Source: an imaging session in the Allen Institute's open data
# A reward spout wired to one cell of a slow ensemble in motor cortex

For 26 minutes, one neuron in a mouse's motor cortex controlled whether the animal got water. In the published version of this experiment, such a neuron fires brief bursts that grow within minutes while most of its neighbours change little. This neuron behaved differently. It stayed active for long stretches, sank to a floor for as long as 40 seconds, and did both in step with other cells, about a dozen of them closely. The group surged when the animal seemed to move and subsided when it seemed to be still. When the task was made harder, the group became less active and the mouse failed more often.

The session shows what a single-neuron interface reads out when its neuron appears to follow the state of the animal. It also separates three signals in one patch of cortex: a volley lasting under a second at the start of each trial, a sequence lasting a few seconds around apparent movements, and a background level that changes over tens of seconds.

## The circuit and the experiment

The upper layers of motor cortex combine input from the thalamus, from sensory cortex and from the neuromodulatory systems that set arousal. They pass the result to deeper cells that command movement. A brain-computer interface gives one of these upper cells, the conditioned neuron, a direct effect on the world.

In the standard task, a tone starts each trial with a water spout out of reach. The spout advances whenever the conditioned neuron's fluorescence exceeds a threshold, set at its median level before the task, and the mouse has ten seconds to bring it in. After a reward, the next trial waits until the neuron has fallen back below threshold. Daie and colleagues (2026, bioRxiv preprint) found that conditioned pyramidal neurons raised their response 2.2-fold within 40 trials, more than the cells around them.

Here, 115 hand-picked cells were imaged 30 times a second, 120 µm deep in the primary motor cortex of an eight-month-old male mouse. The mouse carried genes for the calcium indicator XCaMP-G and the light-gated channel ChRmine. The task was followed by a further 20 minutes of recording, in which brief light pulses stimulated cells. The records do not say which cell class was labelled or how much training the mouse had had. Changes in brightness, the stand-in for firing, are given as percentages of a cell's typical level.

No licks or rewards were saved, so outcomes are inferred. The rig's own timing marks give 122 trial starts, 94 of them to about one frame. Many trials lasted almost exactly 12.28 seconds, as expected of a fixed deadline plus a pause, and I call these time-outs. The rest I call successes. With the best-fitting cut-off, the conditioned neuron's drive to the spout agreed with this division in 69 of the 74 trials timed precisely at both ends. The only sign of body movement is jitter, the small displacement of the brain between measurements taken about 0.7 seconds apart.

## The conditioned neuron belongs to a slow ensemble

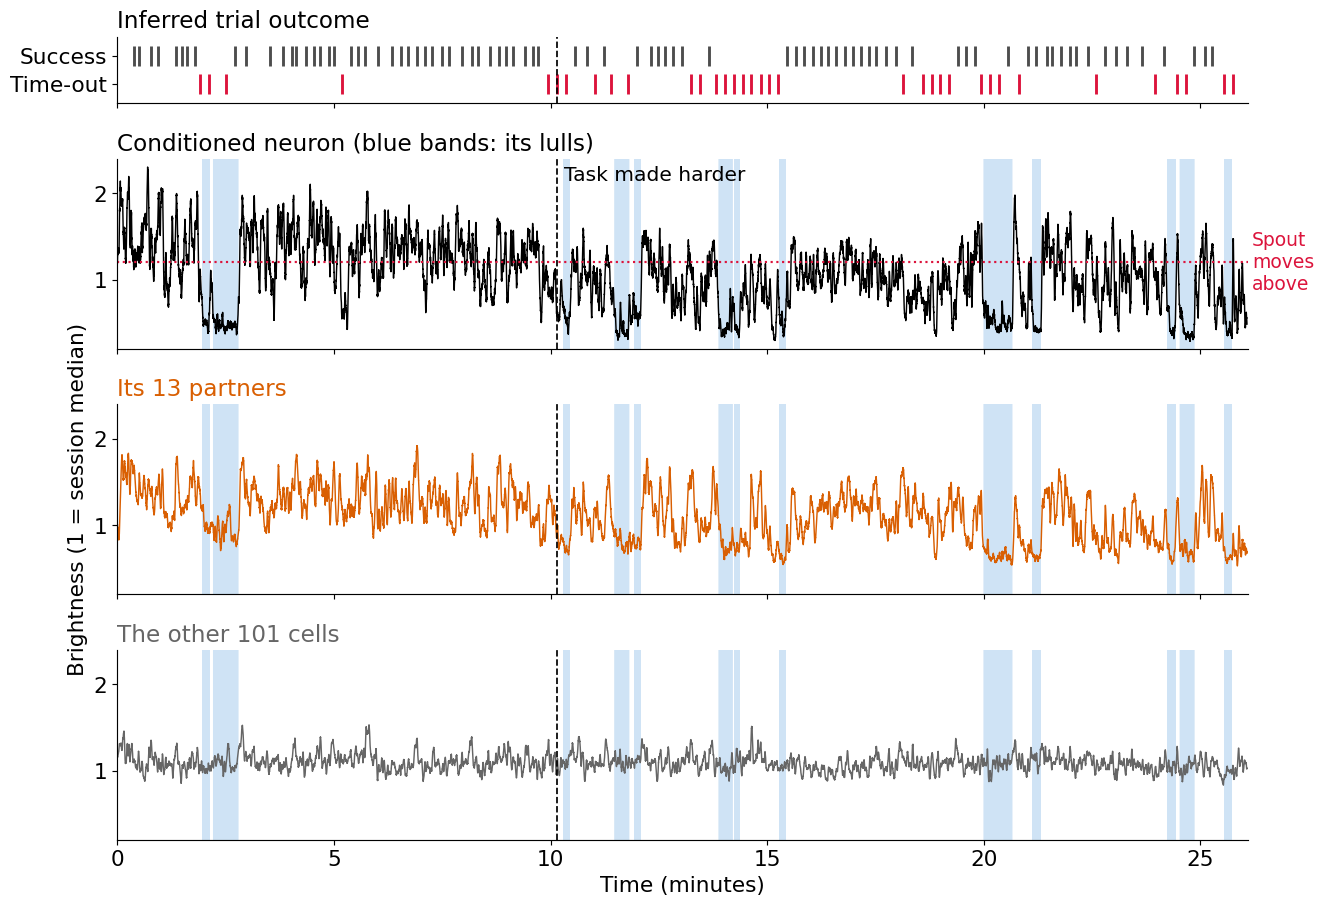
The conditioned neuron spent 53% of the first ten minutes above the threshold that moved the spout, about what a threshold set at its median would give without any effort. Its activity was persistent. Slow drift aside, it took 4.3 seconds to lose most of its resemblance to its own past.

Thirteen cells, which I call its partners, correlated with it above 0.4 in the recording made after the task. The same cells accompanied it during the task, with a median correlation of 0.41, against 0.07 for the other 101 cells. The partners were also slow, with a median persistence of 3.0 seconds against 1.2 seconds for the rest. Across the whole field, the pattern of which cells went with the conditioned neuron was nearly the same with and without the task (correlation 0.87).

Second by second, the partners' average tracked the conditioned neuron with a correlation of 0.76. Shifting the two far apart in time never gave more than 0.20. The correlation was still 0.64 after allowing for brain motion, slow drift and the average glow of the other cells, and no two traces shared the frame-to-frame noise that would betray one cell counted twice.

The ensemble has soft edges, for the partners are the top of a continuum of coupling. They predicted 58% of the conditioned neuron's variance in held-out stretches, but a weighted mix of the other 101 cells predicted 50%. The likeliest mechanism is a widely distributed input to which these 14 cells are especially sensitive. Their coupling does not need the task to be running, although without an earlier recording I cannot say that it predates the task.

## The ensemble falls into lulls, and trials fail

Thirteen times, the conditioned neuron stayed below 70% of its typical brightness for at least eight seconds. These lulls lasted 9 to 40 seconds and filled 14% of the session. In them the neuron was 55% dimmer than at other times. All 13 partners dimmed with it, by a median of 30%. The median cell elsewhere changed by only 2%, although 18 of those cells dimmed by more than 15% and others brightened. A loss of focus or laser power would not be expected to pick out cells in this way.

The brain was unusually still during lulls: jitter fell from 0.38 to 0.16 µm. Fifteen of the 35 time-outs lay mostly within a lull, compared with 3 of the 86 successes.

That the conditioned neuron predicts success is built into the task, and its partners inherited the link despite having no connection to the spout. Among precisely timed trials, they were more active in a success than in a time-out in 79% of pairings, where chance is 50%, but they added nothing to what the conditioned neuron already showed. The other cells scored 58%. The partners' advantage largely reflects the ensemble's decline over the session: within the later, harder stretch they scored 67% and the other cells about 65%. Their level just before a trial predicted little (60%).

The lulls probably mark quiet, low-arousal periods in which the ensemble loses a sustaining input. Without a view of the pupil or the body, arousal and movement cannot be separated.

## A harder task was met with less activity

The conditioned neuron showed no sign of learning. Its mean brightness over the second 20 trials was within 2% of that over the first 20. There was little pressure to change, because 39 of the first 43 trials succeeded (91%).

At about ten minutes, the experimenter cut the gain between neuron and spout by 35%, in two steps half a minute apart. Success fell to 45 of 75 trials (60%). Far from compensating, the neuron became 28% dimmer. Its time above threshold halved, from 53% to 26%, and lulls grew from 8% to 18% of the time.

The neuron's decline cost more than the new rule did. Replayed under the harder rule, its early activity would still have succeeded on about 86% of trials. Its later activity would have succeeded on only about 67% even under the easy rule.

The decline belonged to the ensemble. The focal plane drifted about 2 µm in mid-session and then returned. After its return, the conditioned neuron was still 28% below its early level and its partners 27% below theirs. The median other cell had lost 3%, and the 20 brightest others 9%. Bleaching may contribute. After the task the neuron's average was still 25% down, although its peaks were back to 92% of their early height.

Lost rewards are unlikely to have started the fall, which began just before the first failure of this stretch. My guess is that a vicious circle then sustained it. Fewer rewards lower arousal, lower arousal quiets the ensemble, and a quiet ensemble earns fewer rewards. Satiety or fatigue would look the same, because the rule was never changed back.

## During the task, surges follow movement and an earlier group of cells

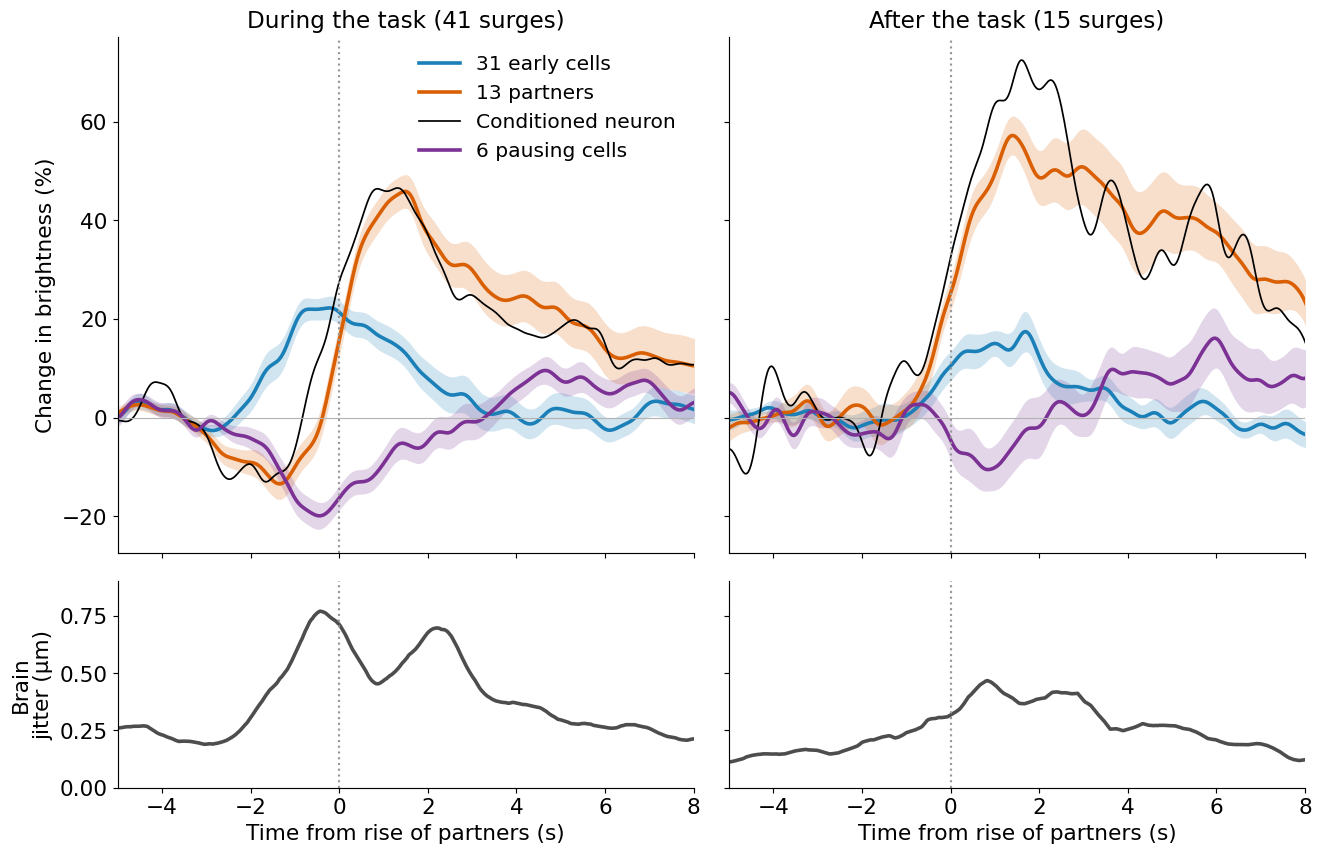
The partners surged 41 times during the task, rising by at least 40% within about two seconds. They were not the first cells to move. Thirty-one early cells rose by about 23% and reached half their peak 1.5 seconds before the partners did. At the same time, six other cells paused, dimming by about 20%. The conditioned neuron and its partners then climbed by nearly 50%, and the partners were still elevated after the early cells had returned to baseline. The partners' small dip before the rise is at least partly a result of picking out sharp rises.

The order was reproducible. Early cells chosen from half of the surges led by 1.3 to 1.4 seconds in the other half. Over the continuous recording, they led the partners by 1.2 seconds in each half of the session, and led the conditioned neuron itself by about 0.5 seconds. A sluggish indicator is unlikely to explain the delay, because the partners could peak within half a second of the start of a trial.

Jitter nearly tripled around the onset of a surge, from 0.23 to 0.64 µm. Sudden rises in jitter, picked without regard to any cell, brought out the same order, although the partners then rose by only 15% on average. The early and pausing cells changed together with the jitter, so some of their signal could be the image moving. Allowing for measured motion removed half to three quarters of the early cells' correlation with the partners, but left a lead of a second or more.

Unexpectedly, the lead almost vanished after the task. The ensemble still surged, 15 times, but the early cells were now only 0.2 to 0.4 seconds ahead. The long delay is therefore unlikely to be a fixed property of the wiring between the groups. A plausible reading is that the early cells follow the movement the mouse makes in trying for water, and the ensemble follows the arousal that comes next. Outside the task, movement and arousal would begin together. If so, the mouse may have been driving its conditioned neuron indirectly, by stirring.

## The start of a trial gets through even in a lull

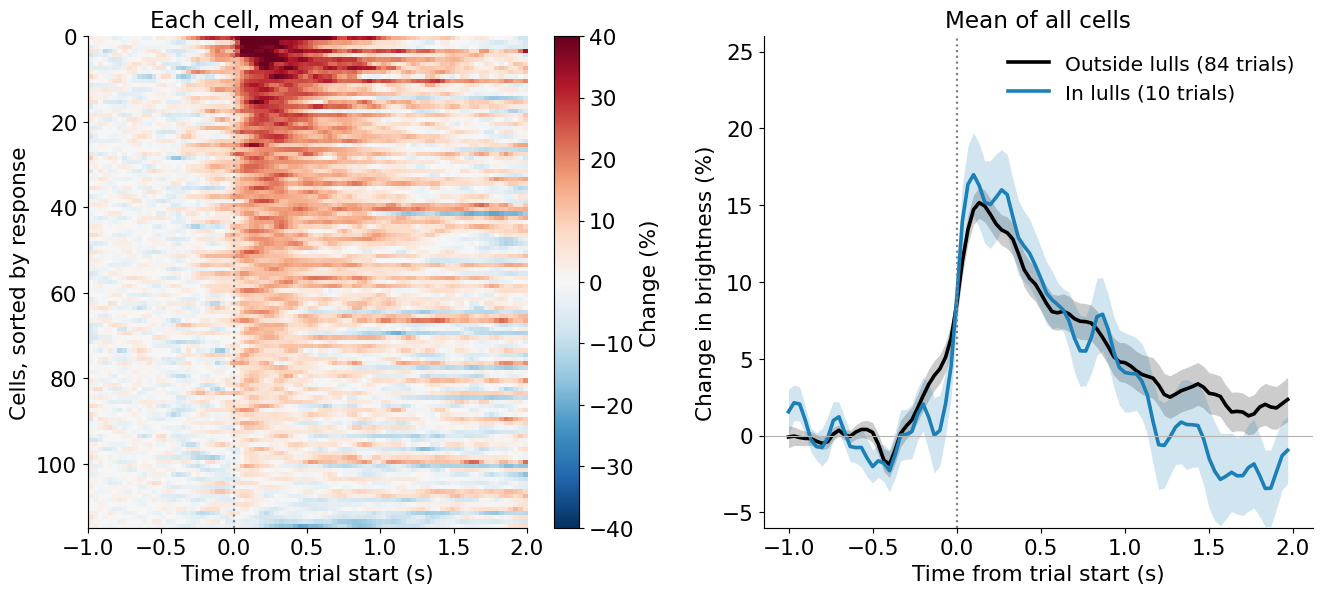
Each trial opened with a fast, widespread volley. Eighty of the 115 traces brightened reliably in the first half second, by a median of 15%, and two dimmed. The population peaked within about 0.15 seconds and had largely recovered after one second. Individual cells kept their own response sizes from one set of trials to another (correlation 0.81). The conditioned neuron rose by 18%. Some cells began about 0.3 seconds early, when the spout should have been withdrawing.

About half of the plotted volley may not be neural. At the deadline of timed-out trials, most traces stepped down by a similar small amount, about 6% of a typical cell's brightness. This looks like stray light that is on during trials. If the whole step is subtracted, the average response falls from 13% to 6%, but 45 cells still respond, by a median of 14%.

The volley changed little with the slow state of the circuit. Before that subtraction, it averaged 14% across all cells for the ten precisely timed starts within lulls, and 13% for the other 84; after it, about 7% and 6%. As plotted, it was 12% early in the session and 13% late, and 13% before successes against 12% before time-outs. The conditioned neuron's own response may have shrunk in lulls, from 19% to 7%, but so few starts cannot settle this.

The volley also did not launch the ensemble's surges. Only 2 of the 41 began within two seconds after a trial start, and the median delay was 7.2 seconds. The tone, or the spout's movement, probably reaches these cells through a fast sensory or alerting pathway separate from the input that sustains the ensemble. On this evidence, the mouse's failures did not come from the cortex missing the start signal.

## A minority of cells runs against the ensemble

Nineteen cells were brighter during lulls than outside them, by a median of 11%. The opposition carried over to the recording after the task, where there were no trials. There the same cells dimmed by 6% on average from two to six seconds after the ensemble surged.

Eighteen of these 19 were among 45 cells that dimmed by about 8% in the last three seconds of a successful trial, when the mouse was presumably drinking. That larger count is fragile. Fewer than ten cells remained clearly suppressed after allowing for the suspected stray light, and only four were clearly dimmer after a success than after a time-out. The evidence supports a small opposing group and falls short of showing broad suppression by reward.

Inhibition from the ensemble would explain the opposition. So would an input that excites one group while withdrawing from the other. Blood vessels that dilate after movement also dim fluorescence over seconds, and could account for some of an effect this small.

## One driven cell does not carry the field with it

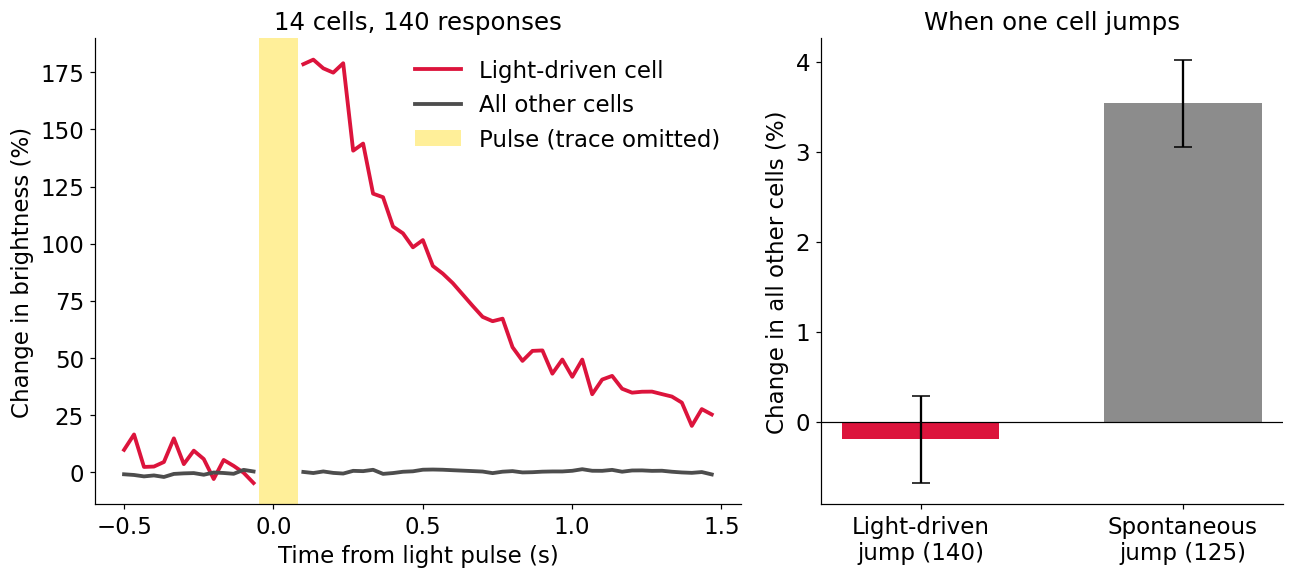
After the task, 1,868 light pulses arrived at intervals of 0.63 seconds. Their targets were not saved, but their effects suggest one recorded cell at a time. Of the 1,573 cleanly recorded pulses, 398 were followed by a large jump in some cell, compared with 125 jumps in matched moments between pulses. In 365 of the 398, just one cell jumped, and cells that responded repeatedly almost never had a regular companion.

Fourteen cells could be tied to particular pulses, because their jumps followed flashes of a characteristic strength. In 140 such responses, the driven cell brightened by about 160%, a figure inflated by counting only large jumps. The signal halved in roughly half a second. If the indicator clears as quickly in the ensemble, its long plateaus reflect continued activity.

The rest of the field did not follow. Other cells changed by −0.2% on average, with a standard error of 0.5%. When a cell jumped by a similar amount spontaneously, the others rose by 3.5%, with the same error. About half of that rise is expected simply because a brightening of the whole field makes a jump easier to detect. Spontaneous events thus come with a little company that a single driven cell does not summon. That company could be recruited by shared input or by many local cells acting together. The test would miss strong connections to a few neighbours, and it says little about the ensemble, because the 14 cells included only one partner and not the conditioned neuron.

## What kind of cells are these?

This one session in one mouse shows a conditioned neuron that shared its surges, its lulls and its decline with a stable group, while the field's fast response to the start of a trial changed little.

Other work suggests an identity for that group. Inhibitory neurons that express the peptide VIP follow pupil size and locomotion, and act largely by inhibiting other inhibitory cells. Szadai and colleagues (2022, eLife) showed that reward and punishment activate most of them across the cortex, including motor cortex. A superficial, persistently active ensemble that seems to follow state and is opposed by a second group fits that description. The field as a whole also looked unlike sparsely firing pyramidal cells: only 6 of the 115 traces were dominated by rare, large events, though noise in dim cells lowers that count.

My guess is that the labelled cells were a mixture of inhibitory types and that the spout was wired to a VIP-like cell. Nothing recorded here confirms it. If it is right, the mouse was being paid for a signal of its own alertness, which may be easy to supply while rewards are frequent and hard to sustain once they thin out.

